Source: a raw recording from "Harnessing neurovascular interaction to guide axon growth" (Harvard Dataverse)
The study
The authors grow microvessels from human brain endothelial cells (hCMEC/D3, unlabelled) and GFP-labelled human brain pericytes in a collagen/hyaluronan hydrogel inside a microfluidic device, and test their barrier. No neurons or axons are described in this assay.

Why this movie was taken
It is one of many stage positions recorded to measure vessel permeability, with or without thrombin. This gel is read from its file name as grown without flow; no thrombin is named. Day 5 is per the paper. 4-kDa FITC-dextran is perfused through the gel, outside the vessels; pump rate and perfusion onset are unrecorded. One confocal plane, one grey 488 nm channel: GFP (bright cells) and dextran (diffuse) cannot be separated by colour; cells or spaces without dye look dark. There are 59 frames, 61.1 s apart, 0 to 59.0 min; time 0 is simply frame 1. Scale 0.82 µm/pixel, about 630 µm across. Images are smoothed, shrunk and shown at one fixed contrast (gamma 0.7), not registered; drift can move cells or take them out of the plane. An abrupt view change at frame 28 is an inferred sample or focus shift. The field need not contain a lumen.

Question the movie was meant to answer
How does dextran fluorescence change over time in the gel and inside any vessel lumen in this plane?

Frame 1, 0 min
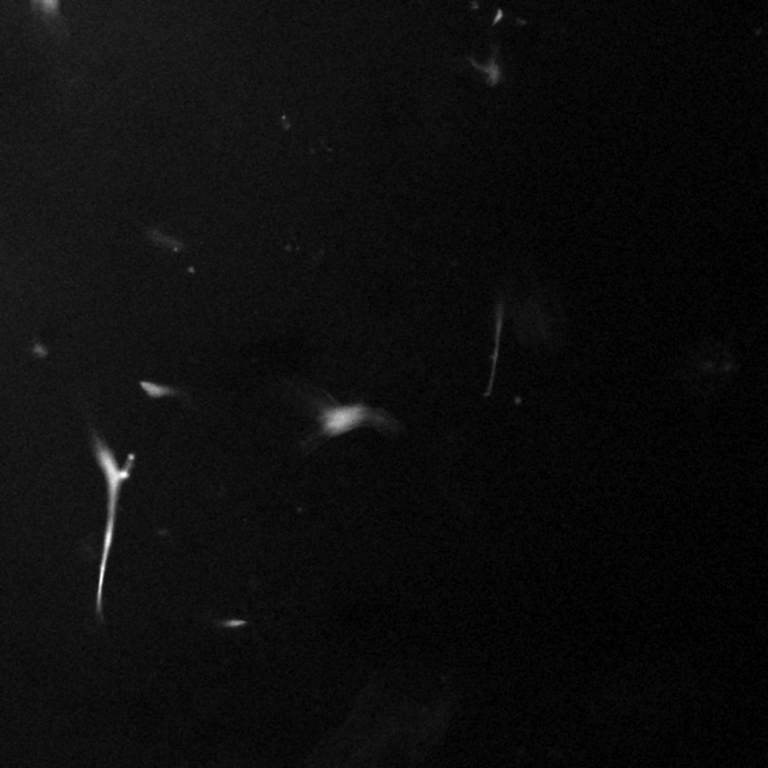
The gel holds only a trace of dextran, so the challenge to the barrier between its two compartments has barely begun. In this co-culture, unlabelled human brain endothelial cells can assemble into tubes with hollow lumens, while GFP-expressing pericytes spread through the collagen/hyaluronan matrix and, in brain vessels generally, wrap the endothelium and help tighten its junctions. A 4-kDa dextran is small enough to diffuse readily through a hydrogel, so the gel should fill first; a tight endothelium would keep a lumen dark, whereas leaky junctions would let dye pass inward. The assay thus reads permeability from outside to inside, here in a gel grown without flow.

The bright cells are most likely pericytes. One extends a slender process with a short, bead-tipped side branch, about 150 µm in all, and another is stellate with several arms, shapes typical of mesenchymal cells gripping a fibrous matrix. Shorter slivers are probably processes crossing the confocal plane, and small puncta may be debris or fragments. The matrix is near-black but several-fold brighter towards the upper left, and a very faint silhouette beside the stellate cell is about a quarter darker than its surroundings. Some dye has therefore probably arrived already, although uneven illumination may add to the tilt. No lumen is outlined: with so little dye around them, most unlabelled endothelial cells would be invisible even if present.

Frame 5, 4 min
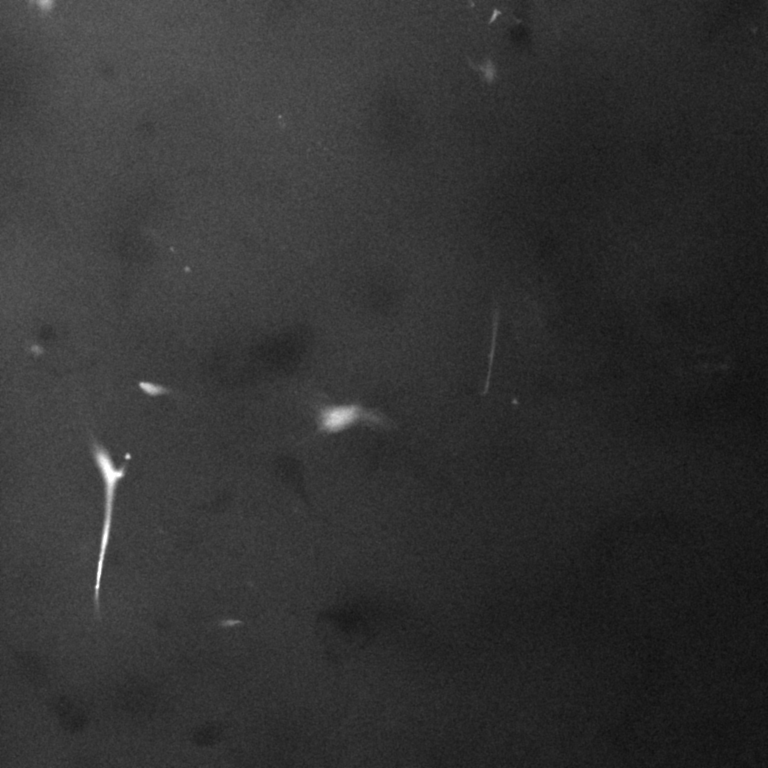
Dextran is now entering the gel and spreading from the upper-left side toward the opposite side, which brightens later and is still dimmer at 4 min. The near third of the field starts about five times brighter than the far third but only 2.6 times brighter by 4 min; fixed uneven illumination alone would keep that ratio constant, so the dye itself is advancing. A 4-kDa dextran diffuses at roughly 150 µm²/s in water (PMC3821608), or a few hundred micrometres in this time, so diffusion could explain much of the spread, perhaps helped by flow from the pump.

As the matrix fills, it reveals dye-excluding bodies: the faint one beside the stellate pericyte becomes obvious by about 1 min, and others follow at many scattered sites. They are mostly soft-edged and about 15–50 µm across; one tapers to a tail. They are probably unlabelled endothelial cells or clusters whose membranes exclude dextran, though some could be lumens cut obliquely. None yet forms a clearly walled tube, so their darkness cannot be read as barrier function.

The brightest pericytes keep their shapes; the fainter processes lose contrast against the dye rather than demonstrably retracting.

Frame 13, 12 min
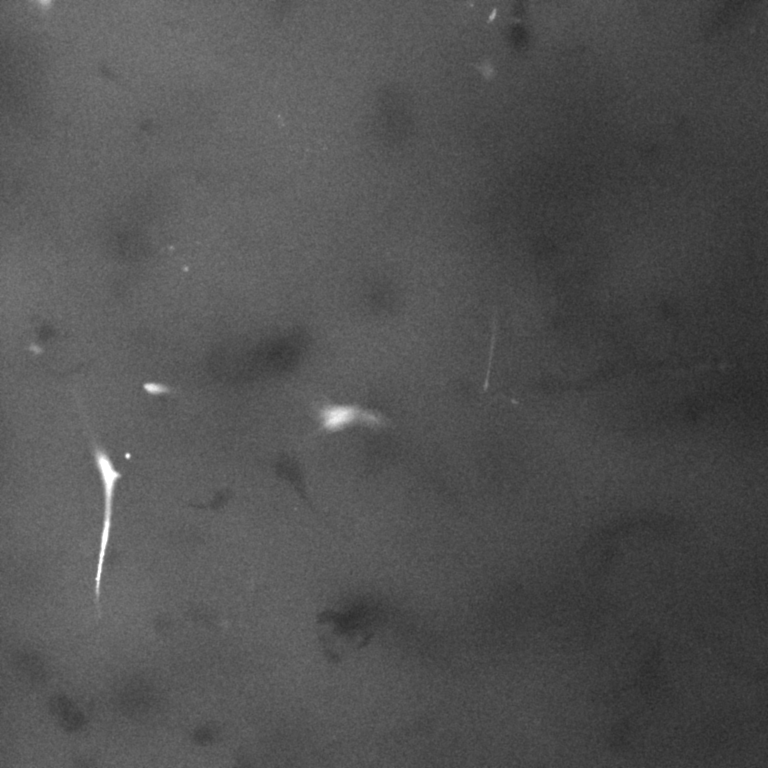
Dextran keeps accumulating in the gel without a burst, roughly doubling since 4 min but more slowly than in the first minutes. The far side, which had begun to fill by then, gains proportionally more, so the two sides draw closer, although the gradient away from the entry side persists. The matrix is still filling, as expected for continuing diffusion from a supplied edge, possibly with slow flow.

The brighter gel now outlines dye-excluding cells more clearly: one below the stellate pericyte tapers into a tail, a smaller one bears a thin process, and a larger cluster has curved arms. These shapes suggest spread, probably endothelial, cells with intact membranes rather than lumens. Faint elongated dark bands on the dimmer side could be vessel segments, but no wall encloses them. The dark bodies also lighten, but only in step with the gel: the large one beside the stellate pericyte stays at about 0.6 of the gel around it. That fits dye above and below the body better than leakage into it.

The branched pericyte loses the visible link to its bead by about 6 min while a faint arm at its upper end becomes clearer, more consistent with slight focus drift than with retraction. A weak GFP sliver fades into the dye background, so its loss need not mean movement.

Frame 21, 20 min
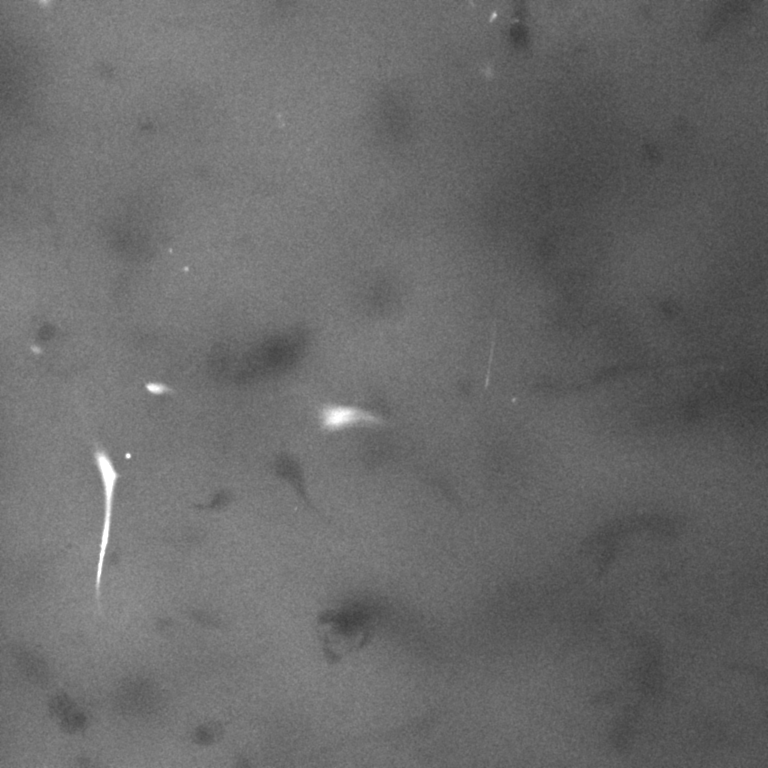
Dextran continues to load the gel gradually, by nearly half again since 12 min, with no sudden advance. The far side still gains on the entry side but remains dimmer. Along the entry side, the initially dimmer lower part has caught up with the upper part, so the early upper-to-lower tilt is gone. This still fits diffusion from a supplied edge, perhaps with slow flow.

The filling matrix now better reveals dye-poor structures on the far side: a thin streak roughly 150 µm long and a curved, branched band about 80 µm across. Weak GFP specks line the streak's outer end, so a pericyte process may run with it, or be part of it. A faint dark strand is also emerging near the lower edge. These could be elongated endothelial cells, cell processes or narrow vessel segments, but none shows a wall around a resolvable lumen, so none reports permeability.

The tailed cell and its smaller neighbour stay darker than the gel and hold their positions, suggesting their membranes still exclude dextran. Between the cluster's curved arms, the space is about as bright as nearby gel, more like matrix open to dye than a sealed lumen.

The pericytes stay put. The branched cell's faint upper arm varies between frames without lasting loss.

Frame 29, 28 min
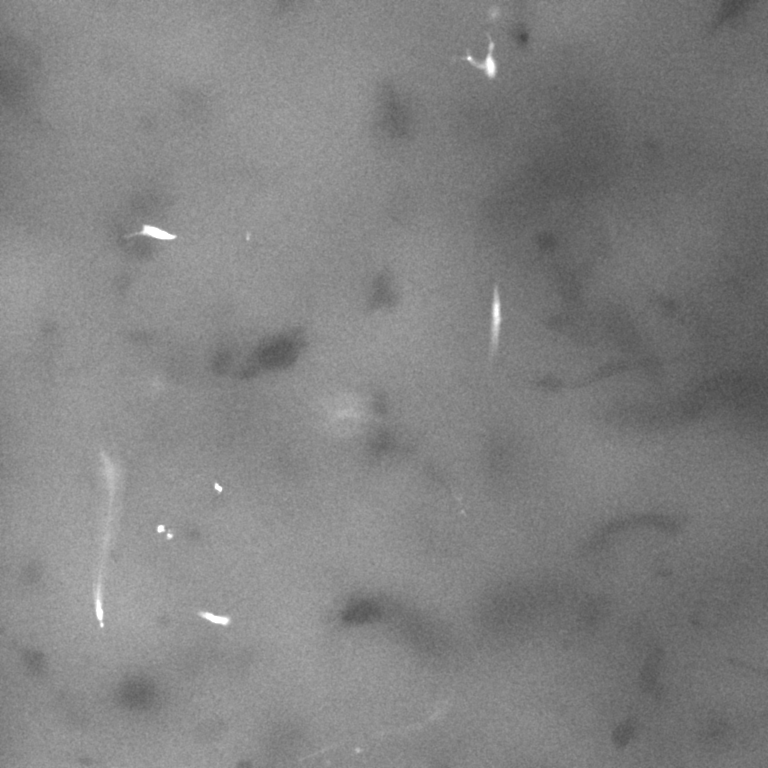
Dextran continues to load the gel steadily through 26 min while every cell holds still. Then, between about 26.5 and 27.5 min, the imaged depth changes, and a different layer of the co-culture comes into view. Dark bodies shared by both views shift sideways by only 2–3 µm, so this is mostly an axial shift, not cell movement; another field of this gel jumps at the same frame, as a stage or sample shift would make it. The gel's brighter step, about 12% in one minute, therefore cannot be counted as dextran entry alone. The far side remains dimmer.

The shift shows how the cells sit in depth. The long pericyte blurs except at its lower tip, so its process runs obliquely through the matrix; the faint far-side filament gives way to a thicker GFP spindle, probably the same pericyte. A branched pericyte sharpens into the plane, and another abuts a dye-poor body, possibly touching endothelium. A faint GFP thread now lies along the lower strand that looked dark before. An off-plane pericyte process may therefore appear dye-poor, or an unlabelled strand may run beside it, so not every dark shape need be endothelial.

The tailed cell leaves focus without evidence of death. The curved-arm cluster is replaced by a tapering dark band at the same place, and the far-side streak now meets a small swollen body. The curved band resolves as an unbranched arc about 80 µm long, so its earlier branch probably lay at another depth. No walled lumen appears, leaving permeability unreadable.

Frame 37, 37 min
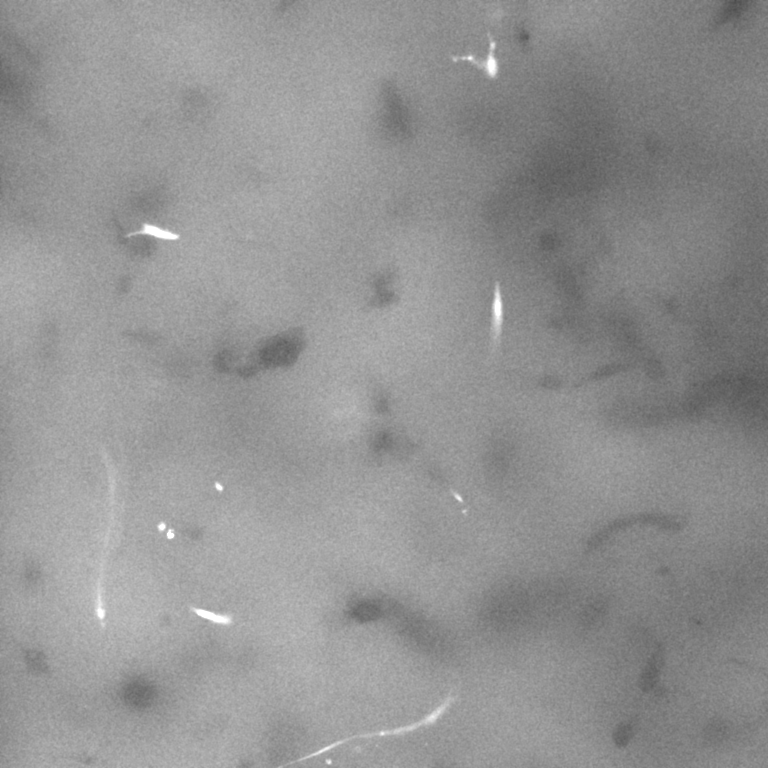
Dextran keeps loading the gel, which brightens by about a fifth between 28 and 37 min without a new front. The entry and far sides rise by nearly equal amounts, so the far side, though still dimmer, keeps closing the relative gap. The pace is close to that before the depth change, so uptake shows no clear slowing yet, although creeping depth keeps this from being a clean measure.

That creep explains the most striking change. A pericyte process at least 150 µm long brightens and sharpens along a path already faintly visible at 28 min, and marked by a dark strand before the shift, so it is coming into focus rather than growing. A small GFP fragment near midfield sharpens too, while most of the long pericyte's shaft fades, as expected for processes crossing the matrix at different depths. The branched pericyte's side arm now shows beads about 10 µm farther out, along a line faintly present earlier; focus again explains this more simply than outgrowth.

The lobed cluster and the arc are now crisper and still darker than the gel, so both continue to exclude dextran, probably as intact cells. The tapering dark band about 100 µm long could be a vessel segment cut obliquely, but it shows no walled lumen, so permeability remains unreadable.

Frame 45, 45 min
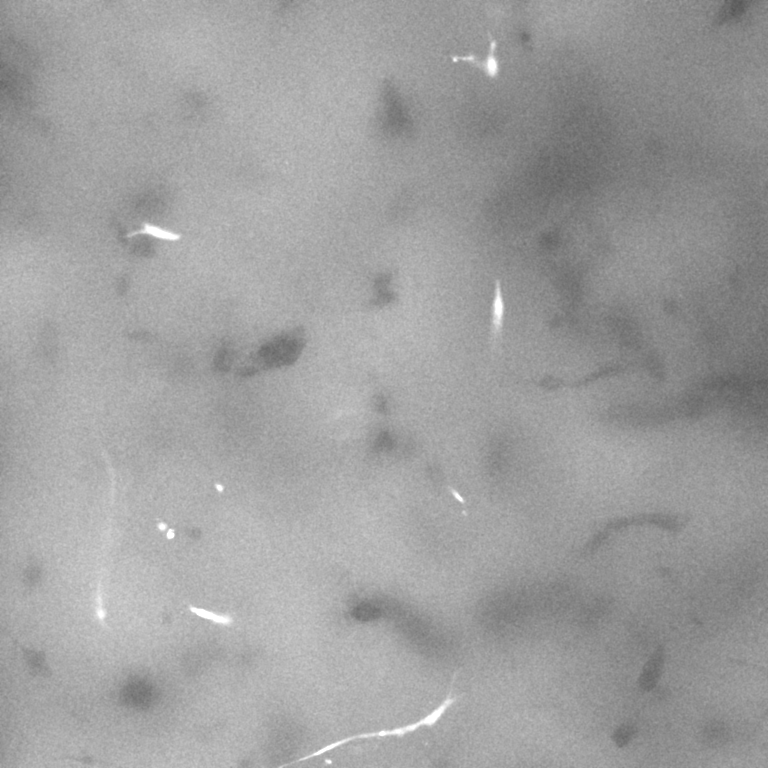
Dextran still accumulates across the gel, by about 12% since 37 min and somewhat more slowly than before, with no new front. The far side stays dimmer but keeps gaining in proportion. The supply therefore continues; how much of the remaining difference is dye rather than uneven illumination or dark material out of plane cannot be told. The imaged depth is still creeping, so this rise cannot be read as an exact uptake rate.

No cell visibly migrates. The long lower pericyte process brightens, and a faint continuation of roughly 20 µm appears beyond its bend. The whole process sharpens together while the other long pericyte's shaft fades further, so focus explains this better than outgrowth.

On the far side, the thin dye-poor streak stays joined to the small swollen body it met when the depth changed, resembling a cell body with a slender process about 80 µm long. That favours an elongated cell over a perfused vessel segment, though its type is unmarked. It, the lobed cluster and the arc remain darker than the gel; the cluster's main body keeps about 0.6 of the gel's signal as both brighten, consistent with continued dextran exclusion by intact membranes. None shows a closed wall around a lumen, so endothelial permeability remains untested here.

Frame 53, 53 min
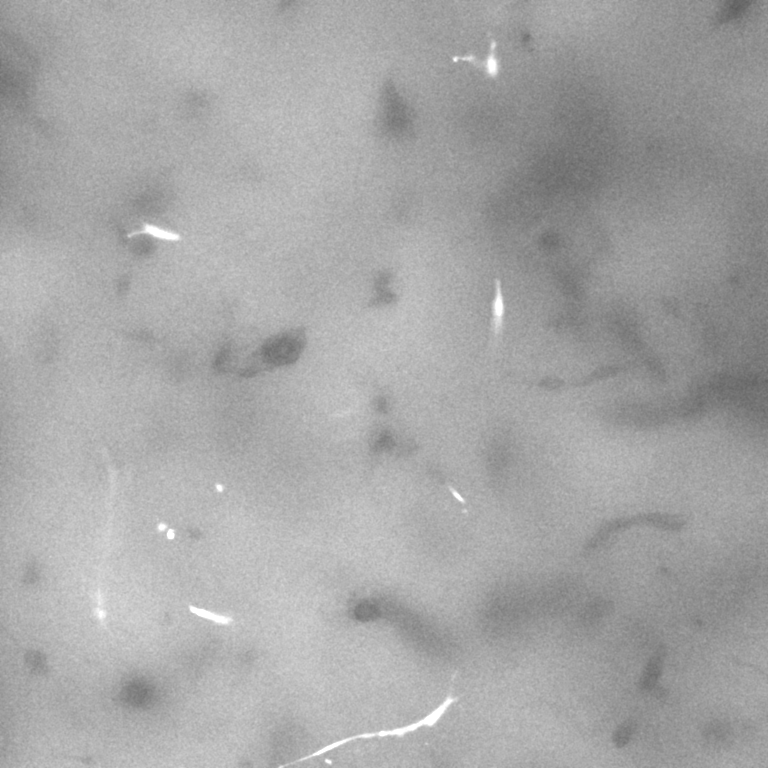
Dextran loading is slower but has not levelled off. The gel brightens by another 7% between 45 and 53 min, and the far side by about 8%, so dye still arrives and the relative gap still narrows slightly. A shrinking concentration difference would produce this slowing. The far side remains dimmer, but shading or dark material at other depths may account for part of that.

The cells hold position while the plane continues to creep. The left pericyte's lower tip dims, and the arc and the rounded end of the tapering band stay sharp. That end looks like a compact body about 25 µm across with a blurred tail, slightly favouring a cell or cluster extending obliquely in depth over an open vessel.

The lobed cluster's main body has a mottled interior, with small paler spots among darker material, suggesting packed cells or internal cell structure rather than one cavity. Its small lobe has sharpened into a crescent about 20 µm across around a centre nearly as bright as the gel. This could be a curved cell around matrix or a small lumen open to dye; the ring is incomplete, so it cannot report leakage. The far-side streak remains joined to its swollen body, keeping the one-cell reading.

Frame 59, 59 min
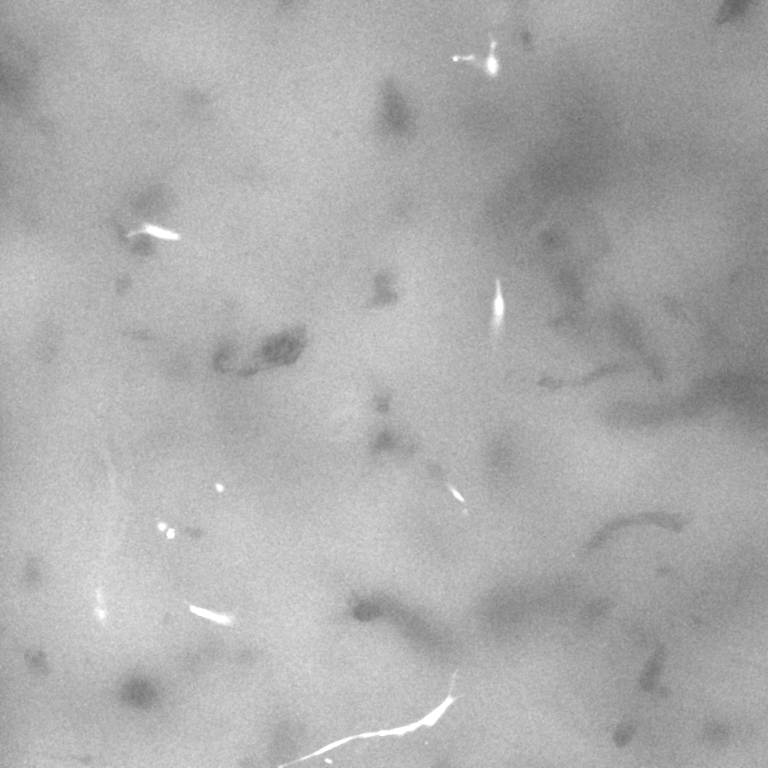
Dextran is still entering the gel when the recording ends. The gel gains about 4% in the last six minutes, at a pace similar to the preceding interval, with no new front, and the far side, although dimmer, gains about 6%. The matrix is therefore approaching, but has not reached, a steady level; focus creep and possible shading prevent calling the remaining side-to-side difference a true concentration gradient.

The cells hold position. The long lower pericyte's upper continuation sharpens while the left pericyte's tip and shaft dim slightly, again fitting processes at different depths rather than growth or retraction. The lobed cluster's main body stays mottled, favouring several packed cells or internal cell structure over a single cavity, and its small lobe is still a crescent open on one side. The far-side streak stays joined to its swollen body, consistent with one elongated cell.

The dye-poor bodies are still darker than the gel, and the lobed cluster's main body still has about 0.6 of its signal, consistent with membranes excluding dextran. A dark band about 30 µm wide, running at least 130 µm to the far edge, is the most vessel-like shape and has not filled relative to the gel, but it lies out of focus. No walled lumen was resolved, so this field documents matrix loading but cannot show whether the endothelial barrier is tight or leaky.

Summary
Human brain endothelial cells and GFP-labelled pericytes share a collagen/hyaluronan gel, and 4-kDa dextran perfused outside any vessel tests which spaces it can enter. At 0 min the gel holds only a trace of dye, weighted to one side, and GFP-bright cells, probably pericytes, stand out. By 4 min dextran is spreading across the field and the far side has begun to fill; by 12 min the gel is about twice as bright again. The side-to-side ratio falls from about 5 at 0 min to 2.6 at 4 min and 1.3 at 59 min, which fits diffusion from a supplied edge, perhaps with slow flow. The filling matrix reveals bodies by exclusion, probably mostly unlabelled endothelial cells and clusters with intact membranes. Around 27 min the imaged plane shifts, exposing other pericytes and sharpening different dark bodies, so intensities before and after are not directly comparable. Later changes in pericyte processes, including the long one sharp at 45 min, fit slow focus creep better than growth. Dextran keeps rising to the end, ever more slowly, without reaching a plateau. No cell convincingly migrates, and the dark bodies remain darker than the gel.

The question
The movie answers the question partly. In the gel, dextran fluorescence rises throughout: fastest in the first 4 min, then progressively more slowly, and still by about 7% from 45 to 53 min and 4% from 53 to 59 min. The far side stays dimmer but gains proportionally more; part of the late difference may be uneven illumination or dark material out of plane. The plane shift near 27 min adds a step of about 12% in one minute, so the curve is not a single uptake measurement. For a lumen, the movie gives no answer. The largest part of the lobed cluster holds about 0.6 of the surrounding gel's signal from 4 to 59 min, brightening only in step with the gel, as dye above and below it would cause. That fits exclusion by cells, but neither it, the arc nor the tapering band has a resolved wall around an interior, so neither a tight nor a leaky endothelium can be inferred.

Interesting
First, most dye-poor bodies look like separate cells and clusters rather than a connected network at 28–59 min. The exception is a blurred band about 30 µm wide that runs at least 130 µm to the far edge and could be a vessel. Assembly may be incomplete here, perhaps because the gel lacked flow; in fibroblast-free fibrin gels, interstitial flow limited vessel regression and improved perfusability (PMC9687519). Confidence is low from one plane; z-stacks with CD31 and nuclear labels, compared with flow-grown gels, would test it.

Second, some dark shapes may not be endothelial. A dark strand near the lower edge at 20–26 min lies along the path where a GFP-bright pericyte process appears from 28 min. It could be the same process lying out of plane, or an unlabelled strand with a pericyte along it. The overlap is clear, the cause uncertain; a second pericyte abutting a dark body at 28–59 min raises the same question of contact. High-resolution stacks with endothelial, N-cadherin and basement-membrane labels would distinguish these.

Third, broad dim zones on the far side persist as dye accumulates. They might be out-of-plane vessels, denser matrix that limits dye entry, or uneven illumination. Confidence in their persistence is high, in any cause low; flat-field correction, z-stacks, matrix reflection imaging and local photobleaching recovery would separate these.

